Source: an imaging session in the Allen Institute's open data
# One grating, a ring of answers: visual cortex in a running mouse

The same vertical grating, flashed again and again, did not keep exciting the same neurons in this mouse's primary visual cortex (V1). One group of cells answered for several seconds. Then, between one flash and the next, it fell quiet and another group took over. All these groups lay on a single continuous ring of activity patterns. Horizontal gratings were far steadier, and each drove much the same cells for an hour.

The likeliest cause is simple. Most of the strongly driven cells care exactly where the light and dark stripes fall on the retina, and a head-fixed mouse moves its eyes mainly sideways. Sideways movement shifts vertical stripes across a cell's receptive field but slides horizontal stripes along themselves. No record of eye position, or of the stripes' exact place on the screen, was available, so the ring is a measurement and the eye movement is an inference. Whatever turns the ring, it accounts for much of what would otherwise pass for shared noise and slow drift in the responses to vertical stripes.

## The circuit and the experiment

V1 receives the retinal image through the thalamus, mainly in layer 4, and passes it to layers 2/3 and 5. Many of its neurons prefer stripes of one orientation. Classical "simple" cells also need the stripes in a particular position, called the spatial phase. "Complex" cells respond at any phase.

The mouse was a five-month-old female. Excitatory and inhibitory neurons alike carried the calcium indicator jGCaMP8s, concentrated in their cell bodies. Eight planes, 400 µm wide and 41 to 313 µm deep, were imaged 9.5 times a second. They yielded 3,938 neurons after likely duplicates were set aside. Activity is given as the relative rise in fluorescence, ΔF/F.

She was at an early stage of learning a change-detection task. A stationary grating appeared for 250 ms every 750 ms, and a lick just after it switched between vertical and horizontal earned water. Each orientation came in two versions, A and B, one a half-turn rotation of the other. Five minutes of grey screen came before and after the hour of flashes, and a short repeated film ended the session.

She ran almost throughout, typically at 45 cm/s, and covered about 1.8 km. For 23 minutes she worked, catching 71 of 108 changes. Then she quit, catching 1 of the next 208, but kept running, now with frequent brief pauses. Unless stated otherwise, the responses below were measured during running.

Gratings reliably excited 60% of the neurons by at least 5% ΔF/F. The share rose from 33% at 79 µm to 86% at 236 µm, a depth trend also reported by O'Herron and colleagues (2020), then fell to 66% at 313 µm. The film drove 78% reliably, including two thirds of the cells that gratings did not excite.

## Phase-tuned cells form a ring

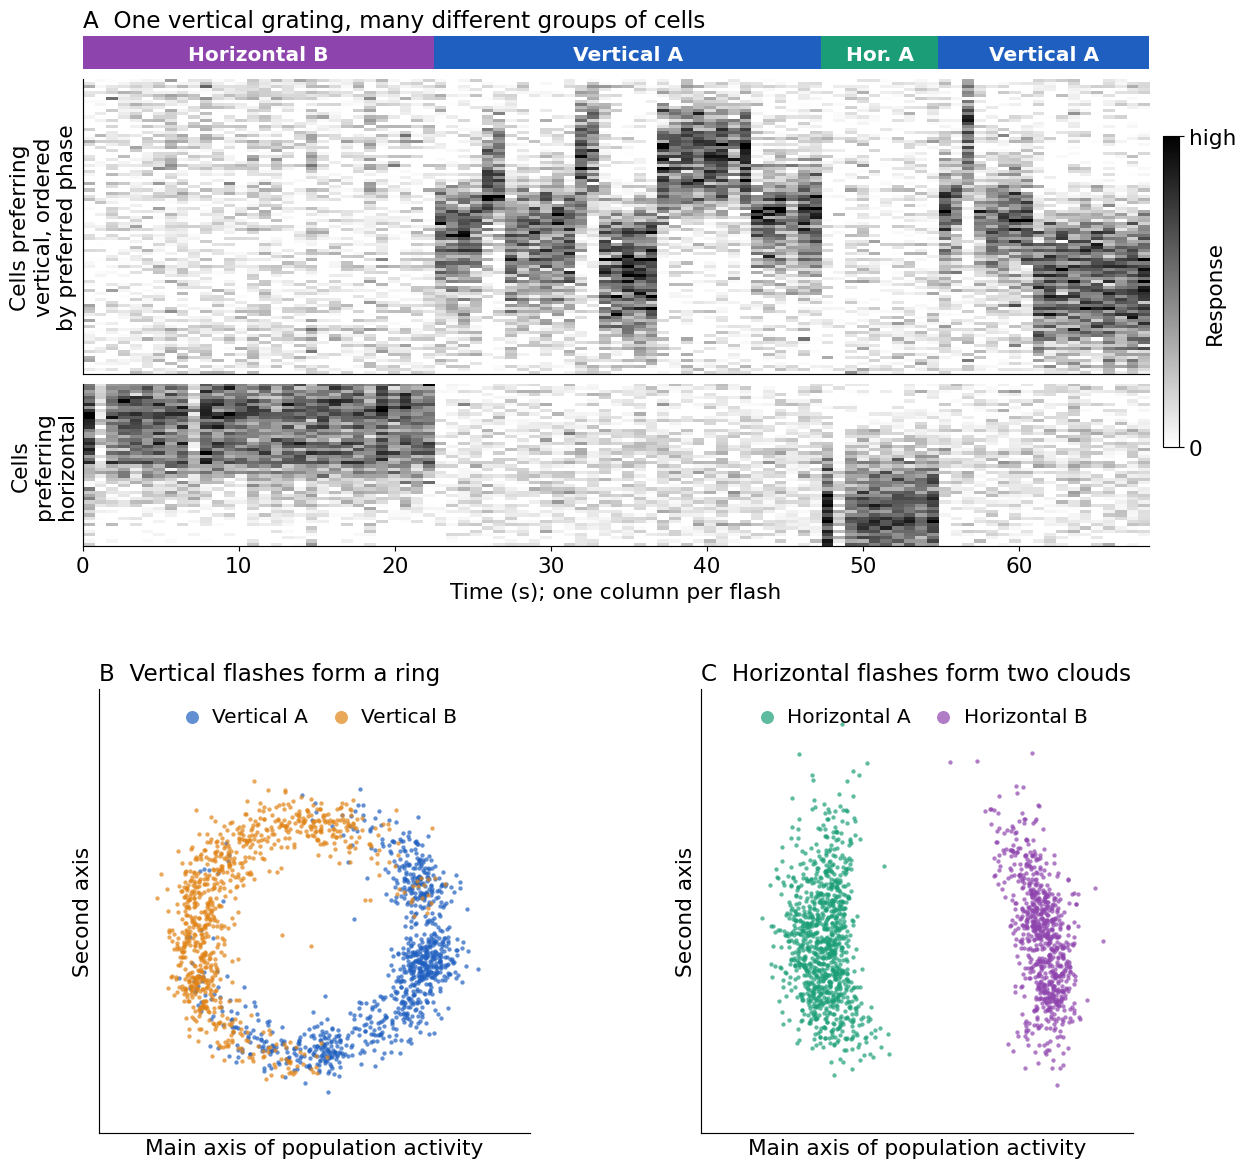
Panel A shows about a minute of activity. During a horizontal grating one band of cells responds steadily, apart from brief dropouts. During an unchanging vertical grating the active band leaps about. In panels B and C each dot is the whole population's response to one flash. The vertical flashes trace a hollow circle, while the horizontal flashes form two elongated but separate clouds.

Versions A and B of the vertical grating were centred 174° apart on the ring. That is what a half-turn rotation should give if it swaps light and dark stripes, and if one lap of the ring is one stripe cycle. Yet each version wandered over more than half the ring. Where they overlapped, the two evoked nearly the same average pattern (correlation 0.82 to 0.91).

The whole column agreed about the position. Two random halves of the population placed a single flash within a median of 4° of each other, and superficial and deeper cells within 9°.

Three in ten neurons were phase-tuned, meaning that ring position, read from other cells, predicted at least a tenth of their response variance on held-out flashes. For these cells it predicted a median of 21%. Knowing which grating was shown predicted 6%, and running speed added nothing. A typical cell responded over about 135° of the ring. The tuning was eleven times stronger in cell bodies than in the tissue around them.

Cells indifferent to phase were rare. Of about 1,060 neurons that vertical stripes drove by more than 20% ΔF/F, 90% fell below a quarter of their peak at their worst phase. Only 2.5% kept more than half. Calcium imaging can exaggerate selectivity by missing weak firing, but by this measure the strongly driven cells are overwhelmingly simple-like. The probable basis is the classical one, separate light-preferring and dark-preferring zones in each receptive field.

Preferences were intermingled. Cells 15 to 30 µm apart differed in preferred phase by 87°, against 90° for chance. A small patch of V1 thus holds cells for every stripe position.

## The pattern holds, then jumps

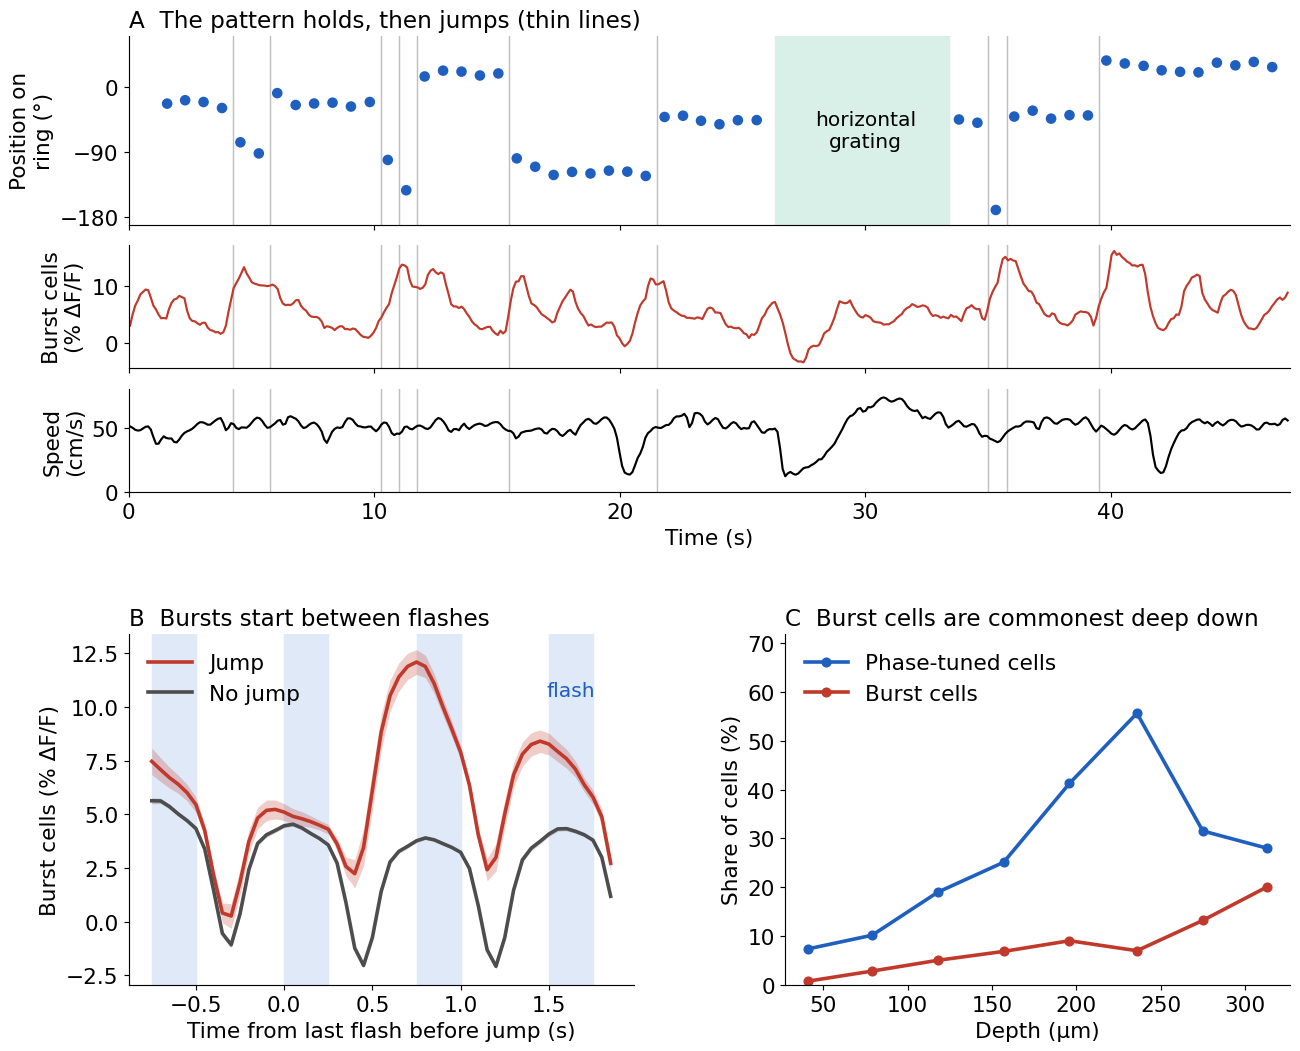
From one vertical flash to the next, the population usually moved only about 5° round the ring. On 329 of 2,217 occasions it moved more than 40°, with a median jump of 94°. This resembles fixations broken by saccades, the quick movements that relocate gaze.

The jumps followed the animal's behaviour. They occurred on 7% of steps during steady running and 28% at other times. When she stood still, the pattern sat about 130° from its running position. Only 13% of jumps fell at the start of a trial, near the 10% expected by chance, which argues against the display resetting the stripes.

A second set of neurons marked the jumps. These 324 "burst cells", 8% of the population, became more active in the grey gap before the new pattern appeared, even allowing for running. Their share grew from 3% at 79 µm to 20% at 313 µm. About a third were also phase-tuned. During steady running, the best burst cells distinguished held-out jumps from holds with a score of 0.93, where 0.5 is chance and 1 is perfect. Changes in running speed scored 0.58.

Burst cells did not need stripes. On the grey screen they were four to six times more correlated with one another than depth-matched cells were. Before the task they mostly fired together in mid-run, and after it mostly as she slowed. Those bursts rose quickly, decayed like calcium signals and were seven times larger in cell bodies than around them, which makes brain movement an unlikely source.

Bursts also accompanied shifts of the ring while it could not be seen. Across a ten-second spell of horizontal gratings, the position shifted by a median of 27° if no large burst occurred and 51° if one did, though the contrast depends on what counts as large.

Other work suggests a mechanism. In head-fixed mice, 97% of saccades are roughly horizontal, and about a tenth of visual cortical neurons respond to them, more often in deep layers (King and colleagues, 2023). V1 receives a non-visual saccade signal from the pulvinar, a higher thalamic nucleus, even on a grey screen (Miura and Scanziani, 2022). The burst cells may carry that signal, or may see the screen's edges sweep across the retina.

Two results call for caution. Horizontal patterns were not immune: a burst lowered the correlation between flashes on either side of it from 0.39 to 0.29, compared with 0.38 to 0.16 for vertical. And although activity in the gap predicted a jump's direction (score 0.95), so did activity one gap earlier (0.84). Some of that apparent direction signal probably reflects where the eye already was.

## Most of the drift is a slide round the ring

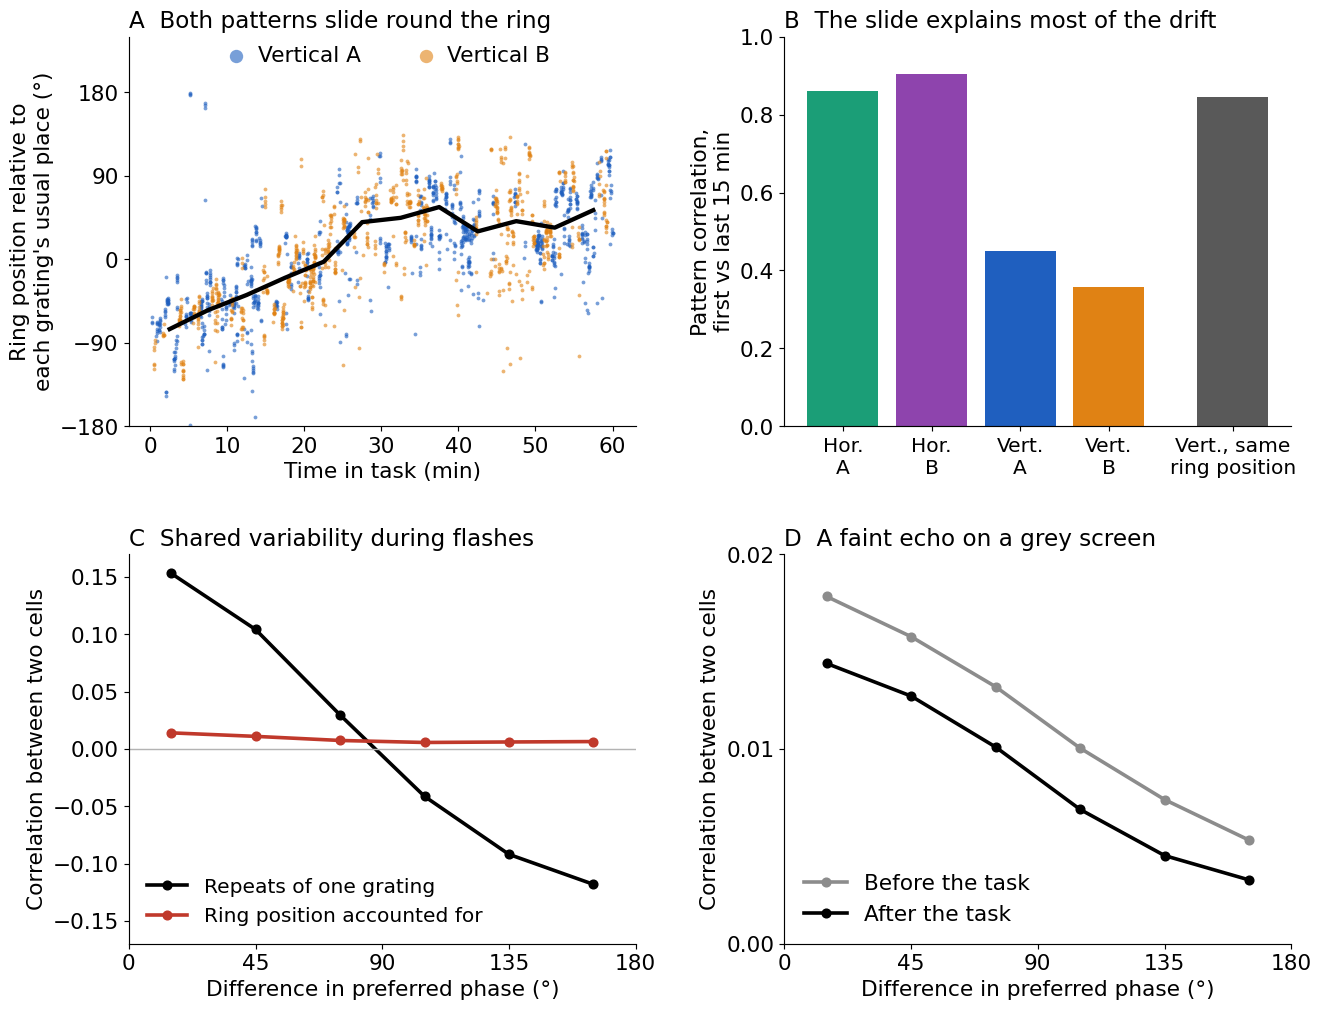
Over the first half hour, both vertical patterns slid together by about 120°, then levelled off (panel A). As a result, the cells answering a vertical grating in the last quarter hour differed greatly from those in the first. Among responsive cells during steady running, early and late patterns correlated at only 0.45 and 0.36 for the two versions. For horizontal gratings the figures were 0.86 and 0.91. A readout trained early to tell A from B ended the hour at 51% correct for vertical, which is chance, and 100% for horizontal.

The cells had largely kept their tuning. Early and late flashes that landed at the same ring position correlated at 0.85 (panel B). Average response size stayed within 15% of its starting value for all four gratings, and the imaging planes moved by no more than 1.5 µm.

A slow shift in resting gaze would explain this without any synaptic change. Behavioural state is already known to mimic drift in neural representations (Sadeh and Clopath, 2022). The slide here ended a few minutes after the mouse quit, so it may have followed her waning motivation, but one session cannot separate that from elapsed time.

## Shared variability, with and without a stimulus

Across repeats of one vertical grating, cells with similar preferred phase fluctuated together (correlation +0.15). Cells with opposite preferences fluctuated in opposition (−0.12, panel C). That looks like cooperating assemblies that inhibit their rivals. But with ring position accounted for, the correlations fell to 0.014 and 0.007. One shared variable produced nearly all of this structure, although it explained only about 16% of a typical phase-tuned cell's variability across repeats.

Could the cortex sustain the ring by itself, as a recurrent network holding a bump of activity without a stimulus? Its behaviour on the grey screen argues against that. Activity along the ring's two axes was typically a tenth of its evoked size. It never exceeded 42%, whereas 99% of vertical flashes during steady running exceeded 67%.

A faint trace of the ring did remain (panel D). Before the task, cells of like phase correlated at 0.018 and cells of opposite phase at 0.005. Afterwards the values were 0.014 and 0.003. The gradient far exceeded shuffled controls, held between separately scanned planes, and was no stronger after 4,799 flashes. It probably reflects shared thalamic input or the known tendency of similarly tuned cells to connect. It is about twenty times weaker than the gradient during flashes.

## A fast middle band and adapting upper layers

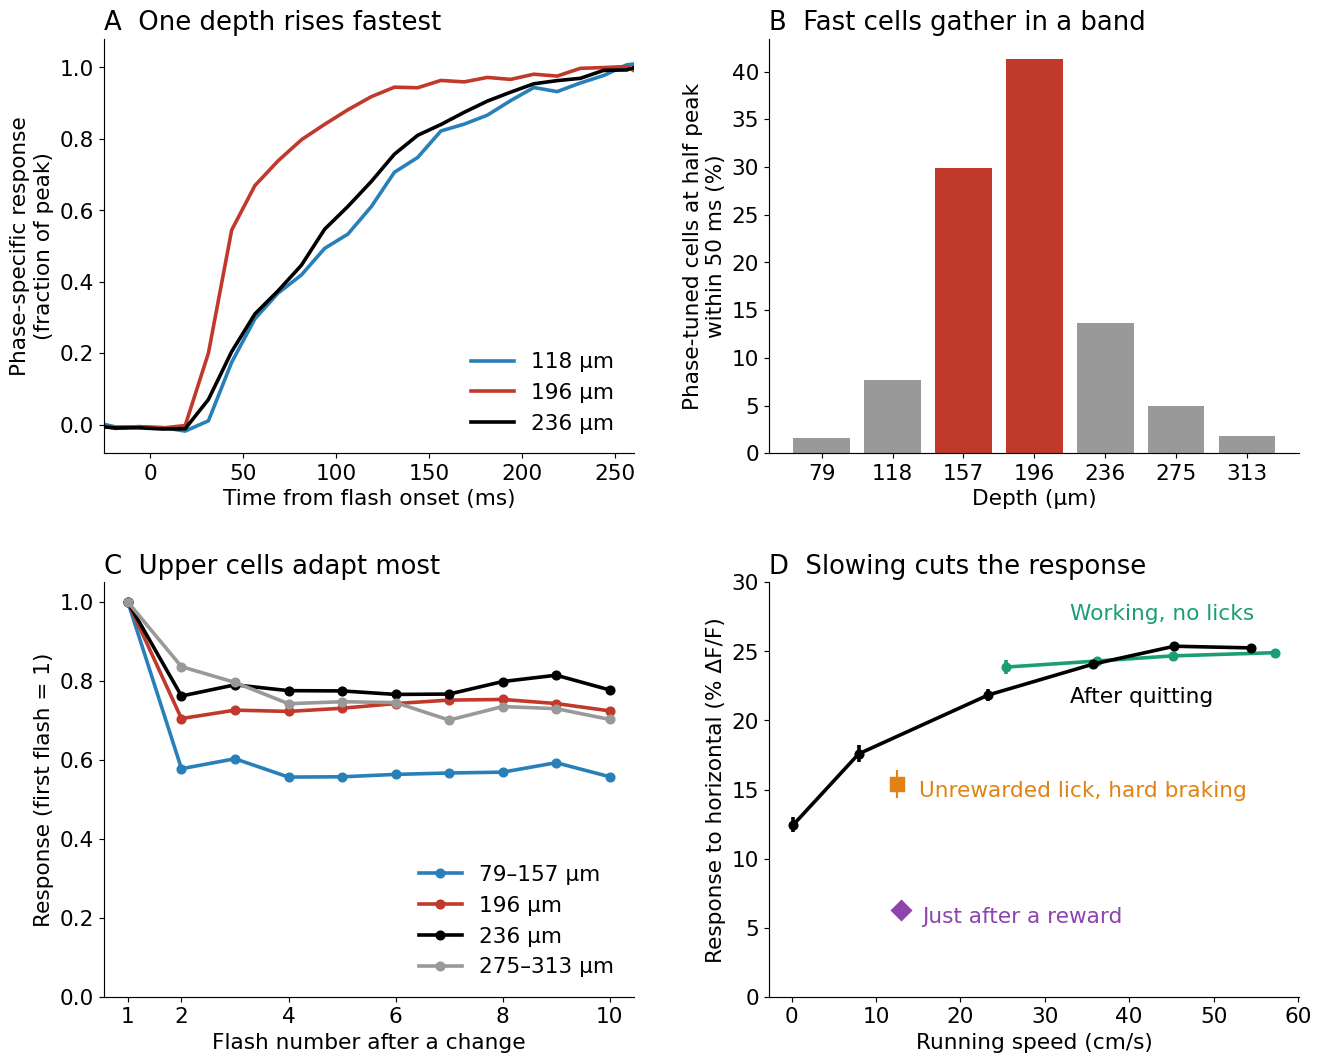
Cells at 196 µm rose fastest. Their average phase-specific response reached half its peak about 40 ms after flash onset, with cells at 157 µm next at 55 ms. At the other depths from 79 µm down it took about 70 to 95 ms. Cells at 236 µm, only one plane below the leaders, took 85 ms and kept climbing through the flash (panel A). Absolute times are uncertain by a few tens of milliseconds, but a clock error would not produce these different shapes.

The lead came from a fast minority. Among phase-tuned cells, 41% at 196 µm and 30% at 157 µm reached half their peak within 50 ms, against 8% elsewhere (panel B). These cells probably receive direct thalamic input and fire sharply at onset. The slower planes began to respond only about 15 ms later, so their long climb may reflect calcium accumulating during steady firing as much as build-up within the cortex.

The band lies shallower than layer 4 is usually placed, so the recorded depths may understate the true ones. The fastest plane was not the most often tuned: phase-tuned cells made up 41% at 196 µm and 56% at 236 µm.

Adaptation also depended on depth. It is clearest for horizontal gratings after the mouse quit, when neither the ring nor licking interfered. Cells at 79 to 157 µm dropped to 59% of their first response by the second flash and settled at 57%. Cells at 196 and 236 µm settled at 74% and 78%, and those at 275 to 313 µm at 73% (panel C). Except in the deepest planes, nearly all the loss came in one step.

Calcium left over from earlier flashes makes the exact size uncertain. If it is counted as response, the upper cells keep about 80%, cells at 236 µm somewhat more, and cells at 196 µm lose nothing. Either way, the upper cells give the most weight to a grating's being new. Depression of the synapses ascending from layer 4 is a plausible cause that this recording cannot test.

## Braking matters more than quitting

When the mouse stood still, in pauses that typically lasted two seconds, responses to horizontal gratings fell to about half their running size. Gaze probably shifted in these pauses too, but the ring also shrank to 56% of its radius, which a shift of phase alone would not cause. Responses grew with speed up to about 35 cm/s and then saturated (panel D). Such amplification by running is well known and is usually attributed to neuromodulators and the release of inhibition.

Giving up the task changed far less. At matched running speed, responses after she quit were 102% of those while she worked. Upper cells lost 6 to 16%, depending on the measure.

The deepest dip came just after success. As she braked and began to drink, the next flash evoked only about a quarter to a third of its usual response. Cells were back to about 90% within 1.5 seconds. Unrewarded licks with equally hard braking left about 60%. Unresponsive cells dimmed by under 2%, so the tissue had not simply left focus. A reward-related change of state could cause the dip, but so could a blink or squint.

## The cortex distinguished changes that the mouse missed

While working, the mouse caught 48 of 54 changes to horizontal (89%) but only 23 of 54 changes to vertical (43%). She also licked in error more often during horizontal repeats than vertical ones, 6.6% against 3.3%.

V1 did not lack the information. Its activity identified the orientation of every held-out flash, including every missed change, because vertical stripes drive some part of the ring wherever they fall. While she worked, the mean early response was only about a tenth larger for changes to horizontal than to vertical, which is within the noise. It was no larger for caught than for missed vertical changes.

Nor did she lick whenever the V1 pattern changed. A jump made successive patterns nearly as dissimilar as a real change did: they correlated at 0.11 across a jump and −0.08 across a change, against 0.48 during a hold. Yet none of the 34 jumps that came while she was waiting for a change drew a lick, where her usual error rate would give about one. Downstream circuits may pool across phase, discount the jumps using the burst signal, or simply rely on the cells that prefer horizontal.

One guess ties her bias to the ring. Each horizontal grating offers a learner a nearly fixed set of neurons to associate with water, while a vertical grating offers a set that keeps moving. An animal early in training might therefore learn "horizontal" first. An ordinary preference for one orientation would fit just as well. Tracking the eye, and shifting the stripes at random on every flash, would test both this idea and the origin of the ring.

